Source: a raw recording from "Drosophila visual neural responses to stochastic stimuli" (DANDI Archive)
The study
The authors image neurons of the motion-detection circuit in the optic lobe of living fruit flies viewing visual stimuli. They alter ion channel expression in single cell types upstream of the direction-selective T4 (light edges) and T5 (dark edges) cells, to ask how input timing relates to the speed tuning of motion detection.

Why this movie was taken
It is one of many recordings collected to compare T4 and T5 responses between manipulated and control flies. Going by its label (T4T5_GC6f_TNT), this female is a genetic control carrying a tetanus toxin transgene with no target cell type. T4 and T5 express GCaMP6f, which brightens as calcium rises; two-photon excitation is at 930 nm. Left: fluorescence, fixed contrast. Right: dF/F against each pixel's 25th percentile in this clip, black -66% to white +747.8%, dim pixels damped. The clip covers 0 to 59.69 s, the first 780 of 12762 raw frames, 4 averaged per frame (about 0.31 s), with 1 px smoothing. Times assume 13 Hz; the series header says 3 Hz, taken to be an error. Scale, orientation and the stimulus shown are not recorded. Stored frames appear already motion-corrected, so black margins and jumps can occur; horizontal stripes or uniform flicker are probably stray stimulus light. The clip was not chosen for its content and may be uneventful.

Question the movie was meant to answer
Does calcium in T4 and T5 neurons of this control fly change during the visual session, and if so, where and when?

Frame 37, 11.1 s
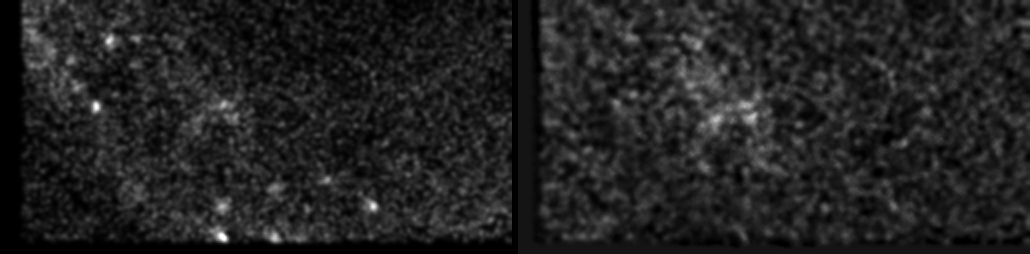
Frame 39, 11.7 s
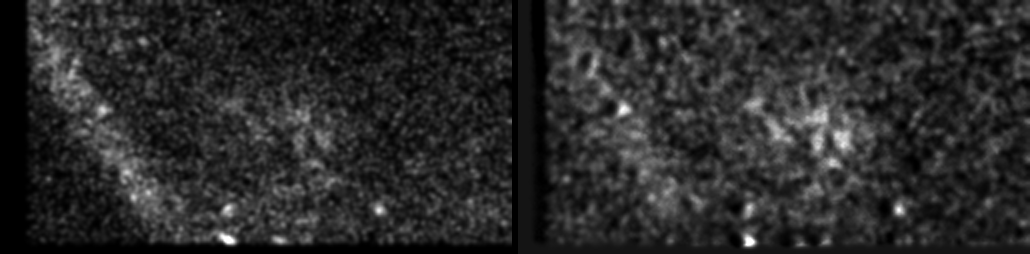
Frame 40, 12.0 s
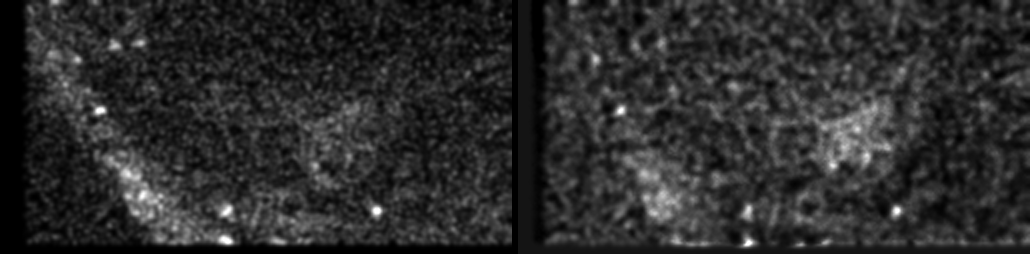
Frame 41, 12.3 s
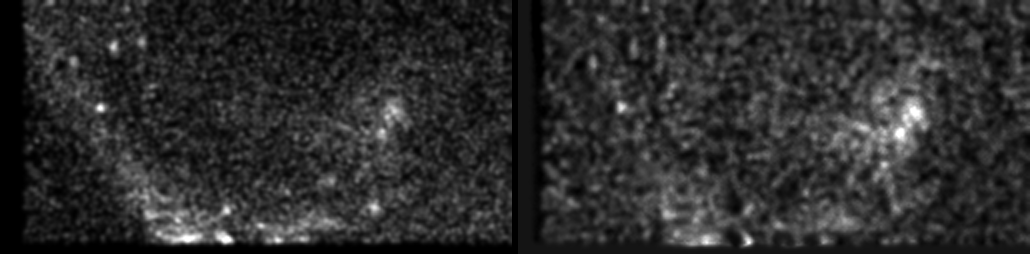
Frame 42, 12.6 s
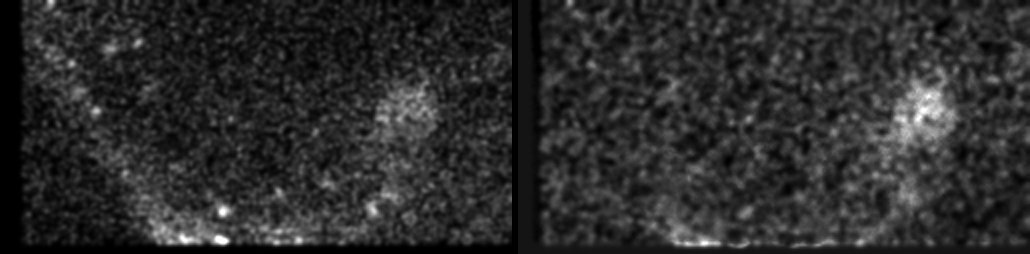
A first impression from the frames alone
The curved layer responds strongly only under rising light, as an ON-only T4 dendrite layer would, while the inner tissue responds in all four sweeps. Seen: the layer brightens strongly at 11.7-12.6 s and 34.5-35.7 s, but only weakly around 23.4-24.6 s and 47.4-48.0 s. The inner tissue carries a recognisable front each time. Known: T4 dendrites lie in medulla layer 10, T5 dendrites lie in the lobula, and both send axons to the lobula plate. Inference: the layer may be medulla layer 10 and the inner tissue lobula plate, so a single plane could show T4 dendrites beside mixed T4/T5 terminals. This would give a within-fly split of ON and OFF pathways from a driver labelling both cells. A generally weaker OFF response plus noise could mimic it, and light polarity rests only on stray haze.

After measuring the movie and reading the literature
Input layer prefers brightening, output area sorts direction
In three of three flies whose curved input layer could be measured, that layer lit up more strongly when the screen brightened than when it darkened, and in the fly examined closely the tissue behind it answered both changes and sorted them by direction, as known fly anatomy predicts.

Fly motion detection splits bright and dark edges: T4 cells gather input in the innermost medulla layer and answer brightening, T5 cells gather input in the lobula and answer darkening, and both send axons to direction-sorted layers of the lobula plate. The first reader suspected one plane showed T4 dendrites beside mixed terminals. The decisive tests, a stimulus record, an anatomical stack and single-type drivers, could not be run, so polarity and neuropil names stay inferred.

"ON-only" fails in this fly. The curved layer gave 65, 22, 62 and 20 over four sweeps, against empty windows of at most 7.3: a rising-to-falling ratio near 3, with rising larger in 12 of 12 blocks in both pairs. The inner tissue answered four of four sweeps, also favouring rising haze, by 1.64.

Direction is the better evidence for the anatomy, and was missed. Fronts travelled one way in two sweeps and back in the next two. The inner tissue holds two adjacent bands of opposite preference, kept across polarity (28 vs 13; 11 vs 24). The layer had no net preference, six blocks each way. This was analysed in one fly. Against the preferred-direction band the layer's ON bias is larger by 1.42 (1.02-1.99) and 2.13 (1.52-3.26): marginal in one pair, clear in the other, from single sweeps.

Two of two other scorable flies agree on the layer: 40.7, 1.2, 27.3 and 0.6 SD, and 9.3, 2.8, 22.6 and 0.7 SD. Falling sweeps drove 11 of 20 inner tiles in the first but only 5 of 24 in the second, and whole-area averages were mostly unclear, so the inner half repeats weakly. Three movies were not scorable; in two of them the layer showed no clear response in any sweep. In other2 the layer reached 428 units outside sweeps, close to its sweep peaks, so rising haze is not its only driver.

Processing is an unlikely cause. Four-frame averaging and smoothing treat both polarities alike; display clipping could only lower ON peaks. The 25th-percentile change panel was not used. The excerpt does limit us to one repeat per condition. Haze changes over 5 s and plateaus, unlike the moving fronts, though it may bias weak OFF values. Movement up to 9 px coincides with rising sweeps and may alter ON amplitudes; focus was not tested.

The source paper could not be opened, but its record takes T4 and T5 polarity as a premise. The nearest opened paper, PMC7069908, already gives the rules. Nothing here is new beyond seeing them side by side in one plane.

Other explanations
1. Generally weaker OFF response plus noise, equal in both tissues. Against: layer/band ratio of ratios 1.42 (1.02-1.99) and 2.13 (1.52-3.26), and in other2 11 of 20 inner tiles answer falling haze while the layer does not (1.2 and 0.6 SD). For: the first interval almost touches 1, inner tissue is ON-biased too, other6 shows few OFF tiles. About 0.10.
2. Stray light: haze steps last about 5 s and plateau, responses are brief moving fronts of about 2 s. It may bias weak falling-haze amplitudes; as main cause about 0.01.
3. Brain movement or focus: shifts up to 9 px at 11-12 s and 6 px at 35 s, both in rising sweeps, so part of the ON amplitude could be affected; it cannot produce opposite travel or direction bands. Focus was not tested. About 0.03.
4. Layer is lobula (T5 dendrites): predicts OFF preference; 3 of 3 flies show the reverse. About 0.01.

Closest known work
Nearest, PMC7069908 (passages opened): review of Maisak et al. 2013. T4 connects medulla layer 10, and T5 the lobula, to four direction-specific lobula plate layers; T4 responds strongly to ON edges with little or no OFF response, T5 the reverse. Same biology; differs in that it used separate T4 and T5 drivers, whereas here compartments are compared in one plane. What is left as new: only that within-plane view in single sweeps, which is not a new finding.
PMC5582866 (passages opened): same anatomy and polarity rules.
PMC13211874 (passages opened): GCaMP6f in T4/T5, ON and OFF edges in four directions to identify axon terminals; no layer-to-plate comparison in the passages read.
PMC8371135 (passages opened): T5 GCaMP6f recorded in lobula; direction selectivity arises in T4 (ON) and T5 (OFF) dendrites.
PMC5047565 (passages opened): terminals form four direction layers.

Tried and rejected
Single inner strip as the reference: its layer/strip ratio runs 1.1, 0.8, 3.6, 1.5, mixing direction with polarity; replaced by preferred-direction bands. Bands defined on rising sweeps alone inflate their ON ratio (2.3 and 2.0) and bands defined on falling sweeps deflate it (1.6 and 1.0); replaced by bands chosen from all four. Bottom-right stripes as OFF-only lobula: weak, mostly one response at 46.8 s, not identified. other5 inner area: haze fit failed (slope -3.59), not used. Could not be run: stimulus alignment, averaging repeats, anatomical stack, T4-only or T5-only drivers. Searches gave no open copy of the source paper and no direct duplicate.

